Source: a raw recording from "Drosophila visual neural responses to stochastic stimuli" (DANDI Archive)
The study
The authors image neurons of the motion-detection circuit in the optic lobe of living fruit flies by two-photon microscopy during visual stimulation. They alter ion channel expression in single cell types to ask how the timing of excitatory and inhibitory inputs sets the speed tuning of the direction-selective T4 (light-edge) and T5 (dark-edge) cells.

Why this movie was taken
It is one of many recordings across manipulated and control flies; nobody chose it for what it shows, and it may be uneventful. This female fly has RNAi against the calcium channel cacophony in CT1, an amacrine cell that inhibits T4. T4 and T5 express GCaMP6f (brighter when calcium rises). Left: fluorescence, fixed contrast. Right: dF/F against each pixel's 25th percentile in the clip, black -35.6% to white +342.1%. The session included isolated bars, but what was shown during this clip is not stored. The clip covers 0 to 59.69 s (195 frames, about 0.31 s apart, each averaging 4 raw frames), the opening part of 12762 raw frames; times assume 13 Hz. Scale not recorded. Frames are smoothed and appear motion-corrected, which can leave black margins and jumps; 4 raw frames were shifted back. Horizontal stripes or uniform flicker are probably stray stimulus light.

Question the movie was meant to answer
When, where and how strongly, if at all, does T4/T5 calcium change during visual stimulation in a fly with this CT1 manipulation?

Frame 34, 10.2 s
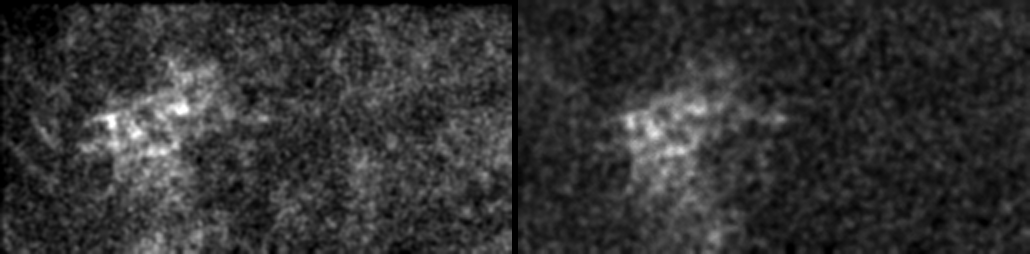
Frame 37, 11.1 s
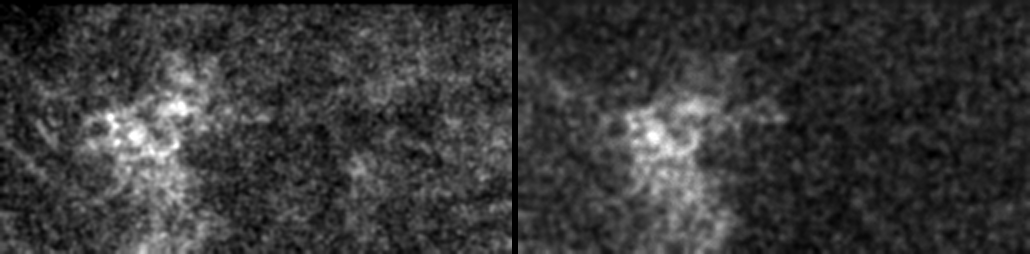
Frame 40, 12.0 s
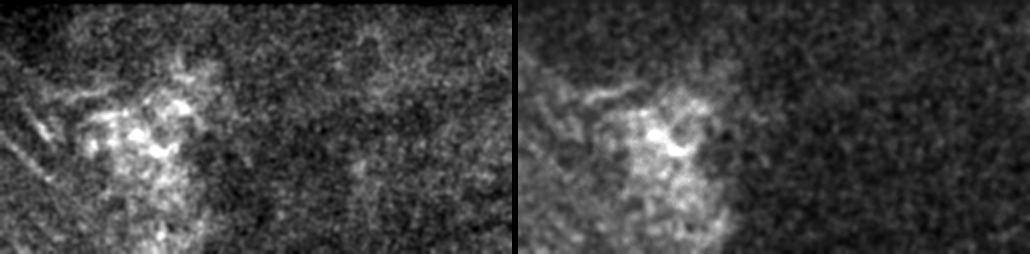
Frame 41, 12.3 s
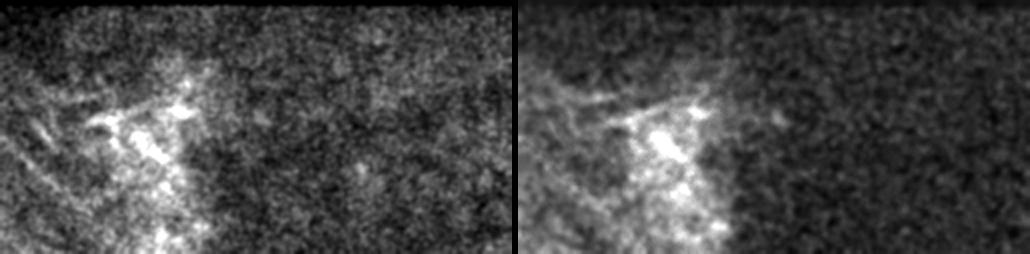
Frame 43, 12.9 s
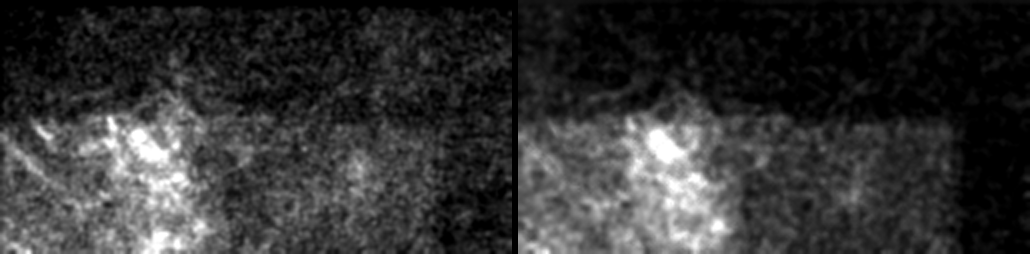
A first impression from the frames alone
Stray-light level alternates between two states and may serve as a hidden stimulus log that separates light-edge from dark-edge responses. Seen: the field-wide offset, shared by the nearly tissue-free corner, is low in the first seconds, raised from about 13 s, lower by about 25 s, raised again from about 34.5 s, lower after 46-48 s and rising in the last second. The steps are roughly 10-13 s apart. The two strong waves (13.2-14.8 s and 32.9-34.8 s) fall at the upward steps. The weak reactivation (24-28 s) and the silent interval at 46-48 s, when other flies respond, fall at downward steps. Inference: if more stray light means a brightening screen, the strong waves would be mainly light-edge (T4) responses, and this fly would respond weakly or not at all when the screen darkens (T5). The notes treat T4 and T5 as inseparable and the stimulus as unknown; the light steps may partly recover both. Bars rather than edges, or a change of screen content unrelated to polarity, are not excluded.

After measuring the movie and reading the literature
Leaked screen light as a partial stimulus record
A faint whole-picture glow that slowly ramps up and down in five of six flies, with similar timing, is almost certainly light leaking from the visual display, and it suggests, without proving it, that this fly answered screen brightening far more than screen darkening.

What could not be tested comes first: no stimulus log, no full recording, no labelled T4 or T5 terminals, and the source paper would not open. Edge polarity and cell type below are inferences.

T4 cells signal moving light edges and T5 cells dark edges (established). With both labelled, the two are hard to tell apart unless one knows when the screen brightened or darkened. The first reader proposed that a field-wide glow supplies this.

The glow is real. In the main fly it rises at 9.5-12.6 s, falls at 21.8-26.8 s, rises at 32.9-36.9 s and falls at 44.6-50.8 s: ramps, not steps. It adds the same amount to bright and dim places, and pixel noise grows with it as for real photons in 5 of 5 testable flies. The darkest regions of four other flies follow the main fly (0.89-0.92); the sixth fly moved too much to judge. Rises agree better than falls, whose midpoints differ by up to 2.5 s. Averaging, smoothing or clipping could not create this. Light leaking from the display is the best explanation, a known nuisance in fly imaging (PMC7515906).

Calcium waves fit swept edges in part. The wave at the first rise runs left to right, and at the second right to left, in 6 of 6 flies. Dark waves follow that pairing in only 2 of 5 flies, and the older band was already active at 1-9 s, without any brightening. Bars or other content remain possible (about 30%).

On this reading the main fly answers brightening (strip dF/F 0.62 and 0.55) and barely darkening (0.04 and 0.03; null 0.013-0.025), except for a small older-band bump near 25.5 s. All five other flies, including both siblings of its genotype, respond to darkening, so its near-silence is not a genotype effect. Bright dominance appears at both ramp pairs in 5 of 6 flies, including controls.

A lower darkening/brightening ratio in 3 of 3 CT1-knockdown flies than in 3 of 3 others was found after the fact. It overlaps at the 99.5th percentile, touches in dF/F, depends on the null chosen for one shaking fly, and rests on one clean control. I give it 9%.

The nearest opened work, PMC13211874, sorts T4 from T5 with ON and OFF edges of known timing. What remains is practical: leaked light can recover approximate brightness timing in these files. Aligning all 12762 frames per fly to it would be the decisive test.

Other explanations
1. Electronic baseline drift: about 1%. Against: variance rises like photons in 5 of 5 testable flies; shared timing.
2. Laser power or bleaching: about 1%. Against: change independent of local brightness in main. Weaker elsewhere: other4 slope -0.17.
3. Scattered GCaMP light as main cause: about 3%. It does add to the signal near active tissue (a check maps; small bumps). Against: far field and corner stay on a plateau at 14-22 s while tissue decays.
4. Bars, flashes or other content whose mean brightness does not give local edge sign: about 30%. For: session name IsolatedBars, activity at 1-9 s in low light, inconsistent dark-wave directions. Against: slow ramps, reversed sweeps at the two rises in 6 of 6 flies.
5. Main fly's near-silence at falls due to field of view, dim expression or individual variation: about 65%. For: 2 of 2 same-genotype siblings respond at falls.
6. CT1 knockdown contributes to the low fall/rise ratio: about 12%.

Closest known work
Nearest: PMC13211874 (opened, passages). T4/T5 recordings always started with ON and OFF edges in four directions, used to assign T4 and T5. Same: edge polarity separates the two types. Differs: timing came from synchronisation, edges at 20 deg/s, C2/C3 silenced.
PMC7515906 (opened, passages): stimulus light within the detection range makes an image artefact in fly two-photon work. Same: origin of the offset. Differs: removes it by filters rather than reading it.
PMC8371135 (opened, passages): T4 ON, T5 OFF; CT1 described as inhibitory input to T5. No cacophony knockdown or OFF/ON ratio in the passages read.
PMC5737883 (opened, passages): T4 and T5 separated by dendrite location.
PMC5582866 (not opened, abstract only): T4 ON, T5 OFF.
Left as new: only using the leaked light to recover brightness timing for these deposited files that lack it. I did not establish that nobody has done this elsewhere.

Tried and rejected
Square two-level steps: rejected (3-6 s ramps). Electronic drift, laser power, bleaching: rejected. Row banding from projector flicker: no left/right row correlation (-0.07 to 0.00); uninformative after averaging four frames. Offset in other6: dominated by motion. Missing-value artefacts in other6 in a check (-999): discarded and recomputed. Near-silence at 46-48 s as a genotype effect: rejected, 2 of 2 siblings respond. Bright-ramp dominance as peculiar to this fly: rejected, 5 of 6 flies show it at both ramp pairs.
Processing: averaging four raw frames, smoothing and contrast limits cannot create a shared additive waveform with photon-like variance in five files. Clipping makes the corner amplitude (42 units, 23% clipped) an underestimate. Margins made the false dip at frames 43-44. Smoothing changes absolute variances, not the comparison within a movie. The excerpt (first 780 of 12762 raw frames) limits this to two rises and two falls, with no repeats.

